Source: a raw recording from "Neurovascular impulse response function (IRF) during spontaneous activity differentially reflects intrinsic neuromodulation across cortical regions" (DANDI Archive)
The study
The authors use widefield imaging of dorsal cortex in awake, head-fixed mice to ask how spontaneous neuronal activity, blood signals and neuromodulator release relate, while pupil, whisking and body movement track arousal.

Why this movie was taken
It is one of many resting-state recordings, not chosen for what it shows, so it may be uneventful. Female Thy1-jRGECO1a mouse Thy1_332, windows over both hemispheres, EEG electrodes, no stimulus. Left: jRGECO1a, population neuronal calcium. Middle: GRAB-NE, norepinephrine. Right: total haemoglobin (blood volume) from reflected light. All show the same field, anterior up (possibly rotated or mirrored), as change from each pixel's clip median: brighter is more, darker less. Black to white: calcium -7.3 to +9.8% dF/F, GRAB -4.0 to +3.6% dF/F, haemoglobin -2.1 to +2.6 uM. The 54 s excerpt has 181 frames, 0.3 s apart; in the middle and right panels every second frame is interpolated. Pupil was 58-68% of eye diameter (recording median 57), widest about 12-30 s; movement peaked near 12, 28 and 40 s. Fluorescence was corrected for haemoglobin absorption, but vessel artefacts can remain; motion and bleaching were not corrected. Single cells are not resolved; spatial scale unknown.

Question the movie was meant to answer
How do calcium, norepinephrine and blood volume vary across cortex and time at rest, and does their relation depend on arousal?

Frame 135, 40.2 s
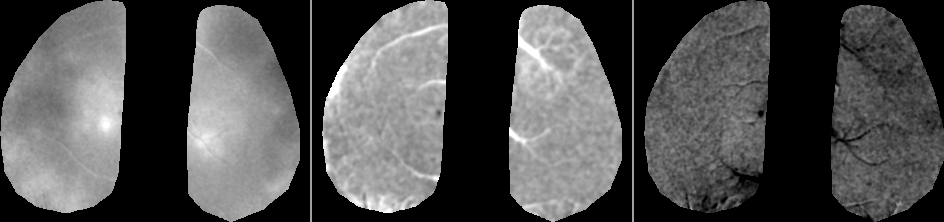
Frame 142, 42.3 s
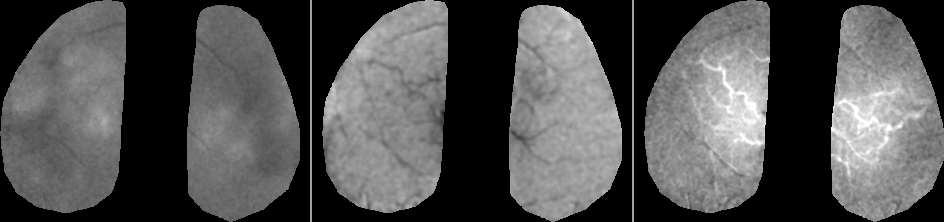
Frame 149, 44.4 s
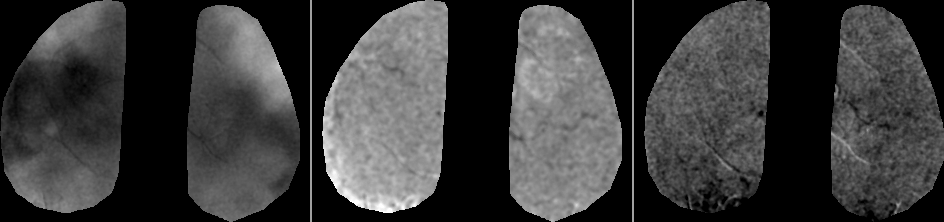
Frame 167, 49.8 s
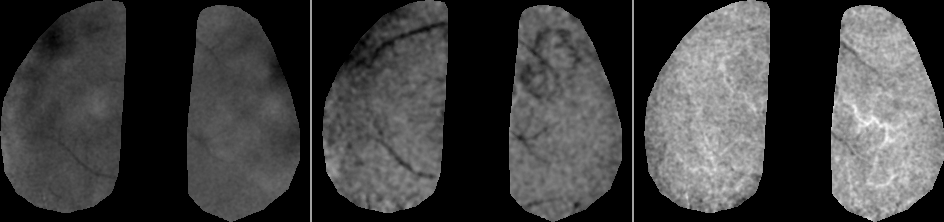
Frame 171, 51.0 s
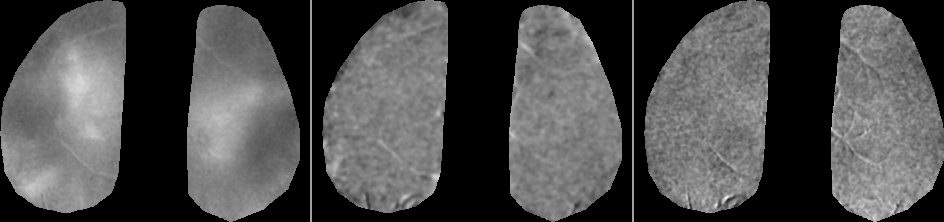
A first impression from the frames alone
A lateral flare flips into silence that is deepest in the lateral cortex that had just been active. Lateral sites are bright at 19.2 and 44.4 s, and one or two frames later lateral or anterolateral cortex is among the darkest while the rest also falls. The notes record the same order at 0.6-1.5 s. Broad silences are therefore not random lapses: a lateral burst often immediately precedes them, and the burst territory undershoots. This resembles a population burst ending in a down state, with inhibition or afterhyperpolarization strongest where firing was strongest. Such an event during wide-pupil wakefulness is notable. Inference only: it could also be a facial or whisking event, or the end of a movement bout.

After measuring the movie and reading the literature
Side-cortex bursts preceded brief cortex-wide quiet
In one 54-second clip from one resting mouse, all five of the deepest cortex-wide calcium lows came within about a second after flares in the outer cortex, but the spots that flared were not shown to be the ones that dipped most, and the order was weak in a second recording and absent in two other mice.

Two tests the strong claim needs came out against it, and a third cannot be run. The claim that the territory that burst is the territory that undershoots fails event by event: a flare's map predicts its own dip no better than another event's dip (p=0.475), and the right hemisphere flared more in four of five events while the left dipped deeper in all five. Nor do flares reliably lead to lows: three of six did in this clip, and the forward test gave p=0.057. Whether these are true down states needs EEG, which is not in the clip.

What is seen is narrower. Calcium sank to a floor five times, at 1.5, 19.8, 36.0, 44.7 and 48.9 s. Before all five, in a 1.2 s window, lateral and anterior flaring was above its 75th percentile, and in four at or above its 90th; no circular shift matched this (0 of 170). It peaked 0.6 s before the low and was not raised after it. Medial cortex showed no such rise; posterior cortex showed a weaker one. At the hottest pixel the swing was +8.1% to -7.2% within 0.6 s. Lateral cortex was lower than medial in four of five lows, as a region, wherever the flare was. The idea came from this same clip, so these p values are optimistic.

Elsewhere the order mostly fails. The same mouse at low arousal has larger, hopping bilateral flares, but 6 of 32 precede a low against 19% by chance; a second threshold gives p=0.035. Three movies from two other mice give none, save one movie with a single low at the stricter criterion.

Could processing produce it? Every third 10 Hz calcium frame was kept, so timing is coarse and brief flares may be missed. Flares are measured against the frame mean, which makes them stand out when medial cortex is low; matching for global level helps only weakly (17 frames). Pixels clipped at black make lateral depth an underestimate. A 54 s excerpt with its own median cannot define a true silence. Vessel outlines sharpen at the lows, so residue remains, though norepinephrine-sensor and haemoglobin signals mostly do not fall with calcium.

Cause is untested. Global calcium follows movement (r=0.83), so the economical reading is sensorimotor events on a low background between bouts. The nearest opened paper shows awake activation followed by cortex-wide deactivation around ripples, strongest in retrosplenial cortex; only the lateral site is left as new. The source paper was not found, and two motif papers could not be opened.

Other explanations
1. Population burst ending in a down state with site-specific inhibition or afterhyperpolarisation (first reader), about 12%. For: drops of more than 10% dF/F at two flare pixels within 0.6-0.9 s, to below the pre-flare level; lateral deepest in 4 of 5. Against: flare map does not predict the dip map (p=0.475); right hemisphere flared more in 4 of 5 events while left dipped deeper in 5 of 5 (left lateral SD is also larger); flares in the low-arousal movie decay to about baseline on average (+4.9, +1.1, +0.2%); order absent in two other mice. Firing and inhibition were not measured; EEG not available here.
2. Facial, licking or whisk event with later suppression, about 15%. For: site and bilaterality fit orofacial/barrel cortex (inferred, no atlas registration). Against: whisking and movement bins at 44-46 s (0.08; 2.2) are unremarkable; 2-s means cannot resolve a twitch. Untested.
3. Interictal-like events of transgenic mice (PMC5604087: anterolateral, bilateral, brief), about 5%. Against: variable sites, shapes and amplitudes; different genotype. Untested without EEG.
4. Artefact (illumination, motion, haemoglobin correction), about 8%. Against: GRAB did not fall with calcium by more than 0.3% in four of five lows (it did at 121); haemoglobin has no consistent excursion at the lows and rose afterwards in most. For: vessel outlines sharpen at the lows (template vs global calcium r=-0.52), so vessel residue or motion remains; GRAB and haemoglobin are interpolated on even frames, which blurs this check.

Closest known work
Nearest opened: PMC9876570 (passages): awake mice, a rise in voltage across neocortex before hippocampal ripples, then cortex-wide deactivation, strongest in retrosplenial cortex; same: awake activation then widespread deactivation; differs: retrosplenial, about 100 ms, ripple-locked. PMC9722264 (passages): cortical bursts alternating with silent periods, and it cites slow-wave-like activity in awake rest; differs: its burst-silence recordings are under anaesthesia, waves often start frontally. Left as new: only the lateral/anterolateral site of the preceding flare in one mouse. PMC5604087 (passages): brief anterolateral bilateral epileptiform events; differs: large, stereotyped, other genotypes. PMC6181368 (passages): Thy1-jRGECO1a half-decay 110-180 ms in cells, so a fall within one 0.3 s frame is compatible. PMC11177117 (passages): instrument. PMC4686423 (not opened, abstract): local slow waves with silence at low arousal. PMC3928052 and PMC6596702 (spontaneous motifs; cycling between modules; titles from a reference list) may be closer but could not be opened.

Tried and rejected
Site-specific undershoot: cross-event permutation p=0.475. Per-pixel residual autocorrelation at 0.6 s shows no general negative rebound (median +0.10 main, +0.15 same mouse). Removing each pixel's global gain gave more negative flare-to-minimum correlations in main (percentiles 0.01-0.19) but not in the same mouse's other movie (0.09-0.92); this regression can bias maps at minima. Simple lagged correlations of pre-maps with minimum maps were mixed and mostly within the null range. Forward test p=0.057. Left/right comparison went against site-specificity. Across five minima stronger flaring went with deeper lateral dip (r=-0.80, n=5), but weaker or opposite in the others (-0.39 to +0.53). Not run because not possible here: EEG alignment, 10 Hz face video, triggering on lows across the full 10-min recording.

